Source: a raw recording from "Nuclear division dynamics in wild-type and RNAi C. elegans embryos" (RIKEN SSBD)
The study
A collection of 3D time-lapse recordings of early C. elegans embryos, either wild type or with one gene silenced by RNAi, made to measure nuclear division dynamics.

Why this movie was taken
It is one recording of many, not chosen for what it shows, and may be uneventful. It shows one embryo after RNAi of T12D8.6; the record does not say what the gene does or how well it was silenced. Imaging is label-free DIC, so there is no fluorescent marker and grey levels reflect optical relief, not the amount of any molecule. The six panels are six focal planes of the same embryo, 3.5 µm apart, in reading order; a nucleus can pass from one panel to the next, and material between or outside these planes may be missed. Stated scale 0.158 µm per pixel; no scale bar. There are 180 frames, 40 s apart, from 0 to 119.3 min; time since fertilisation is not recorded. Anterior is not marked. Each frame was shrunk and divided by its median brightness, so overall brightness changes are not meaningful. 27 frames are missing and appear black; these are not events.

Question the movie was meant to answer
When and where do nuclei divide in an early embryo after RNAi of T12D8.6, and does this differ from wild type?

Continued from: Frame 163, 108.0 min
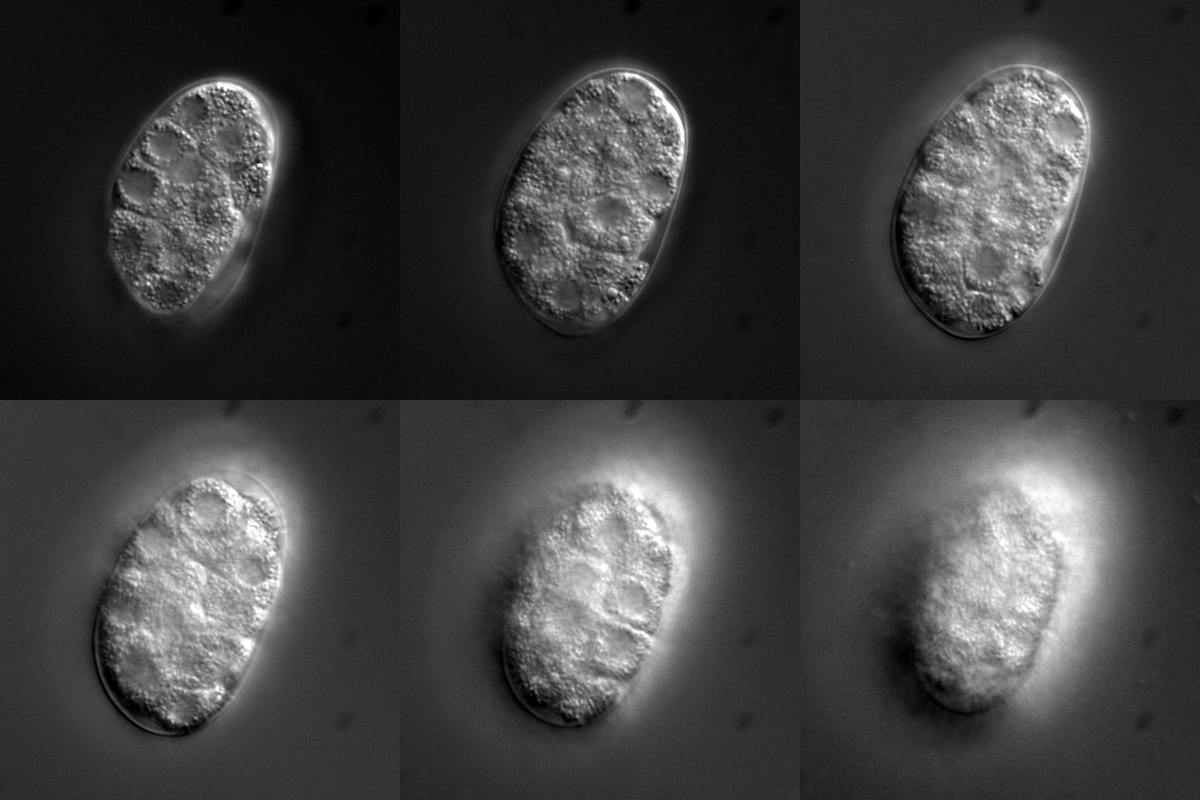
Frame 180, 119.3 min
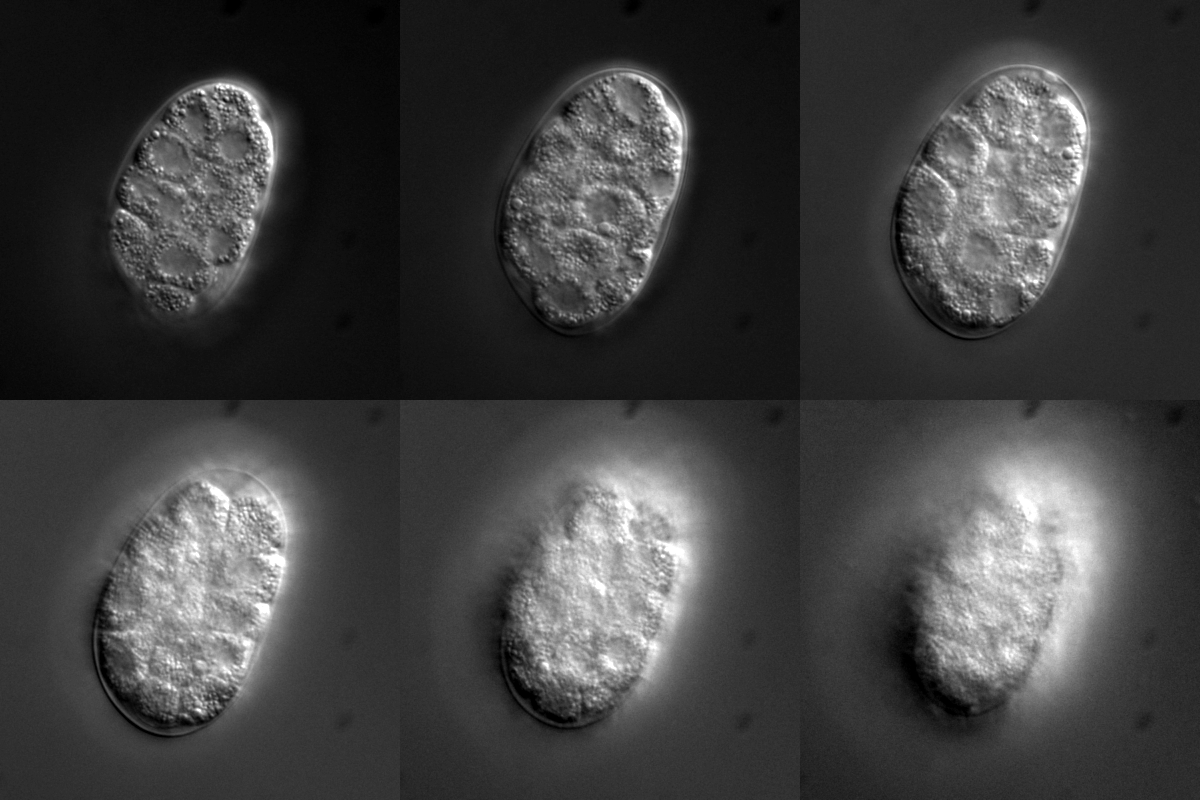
The AB lineage is probably entering its fifth round of division as the recording ends, while the presumptive E daughters complete much of their inward movement. Many nuclei are large and sharply bounded at 112.0–115.3 min. Those in deeper planes fade by 117.3 min and are largely unrecognisable at 119.3 min, while several shallow ones become hazier. Two flank cells round into strongly convex lobes and notches open beside anterior cells, as expected when mitotic cortical tension rises. Envelope breakdown is therefore likely in many cells, but spindles are unresolved. The AB interval is at least about 27 min, continuing the lengthening seen in wild type.

The anterior E daughter's nucleus lies about 11 µm beneath the ventral shell by 113.3 min and stays there. The ventral-posterior gap, widest around 110–112 min, narrows substantially by 117.3–119.3 min as neighbouring cells close in outside it. This is consistent with ingression and covering during early gastrulation, although repacking may contribute. Both presumptive E daughters still hold round nuclei, about 40 min after E divided, matching the 40–42 min cycle reported in wild type [PMC4152275].

Across the recording, division order and geometry show no clear defect, but the tempo is slower than in wild-type embryos of the collection. One embryo with unknown silencing cannot assign that to T12D8.6.

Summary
The early *C. elegans* embryo couples polarity to the cell cycle, so its lineages divide at different times and places. The pronuclei met by 6.7 min, as a pseudocleavage furrow relaxed. Envelope breakdown probably began at 12.7–14.7 min; the zygote furrowed from 16.7 min and by 19.3 min had split into a larger AB and smaller P1. AB furrowed at 33.3 min across the long axis; P1 followed roughly along it, making four cells in a rhombus by 37.3 min. AB's daughters were in cytokinesis at 50.0–50.7 min, EMS at 54.7 min and P2 at about 60.6 min.

Later AB rounds came near 67–70 and 89–95 min, with a fifth probably starting at 117–119 min. MS divided at 77–79 min, E just after, C probably at 83–87 min and P3 at 94–97 min. From about 100 min a presumptive E daughter sank inward, probably beginning gastrulation. Cells rounded around division and flattened afterwards, probably through changing cortical tension and adhesion. In other work, PAR proteins bias cell-cycle regulators and spindle forces; this label-free movie shows the resulting geometry and timing, not those molecules.

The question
The movie answers this partly. It places the early divisions well: unequal first division at 16.7–19.3 min, transverse AB at 33.3 min, roughly longitudinal P1 at 36.7–37.3 min, AB daughters largely in depth at 50.7 min, longitudinal EMS at 54.7–55.3 min and P2 by 60.6 min. After about 68 min, crowding and depth allow mainly AB rounds and a few traceable cells to be timed, not every nucleus.

Order and geometry match wild type. Tempo does not: AB's first to fourth rounds span about 57 min, against 45–49 min in four wild-type embryos of the collection, so the schedule is roughly 16–28% slower overall. A second T12D8.6 RNAi embryo took about 49 min, like the slowest control. The slowing is therefore not consistent between the two, and temperature, unrecorded here, could explain it. With unknown silencing, neither a subtle effect nor dispensability of T12D8.6 can be concluded.

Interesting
1. AB's daughters divided with a consistent skew: at 50.7 min their deep portions lay farther anterior than the shallow ones. This could be left–right symmetry breaking by chiral cortical flow, which skews these divisions by about 20° in other work [PMC7394549]. I am fairly confident of the skew, but not of its handedness, because plane direction is unstated. Calibrated imaging of labelled myosin and spindles, with flow perturbed, would test it.

2. A presumptive E daughter's nucleus moved from about 6 to 11 µm beneath the ventral shell between 99 and 113 min, and neighbours then closed over it. E's daughters stayed undivided for about 40 min while MS's divided after 25. This resembles E-cell ingression during a lengthened cycle. Confidence is moderate, because identity rests on tracking through crowded planes; an endoderm reporter with labelled membranes and myosin would test it.

3. AB rounds lengthened from about 18 to 22 and then at least 27 min, and wild-type controls lengthen too, from about 14–16 to 17–18 and then 24–27 min. Falling cell size is one candidate, since AB cycle duration scales moderately with size in other work [PMC4309120]. The trend is secure, its cause unknown; labelled histone timing at controlled temperature in embryos of altered size or ploidy, with replicate RNAi, would test it.

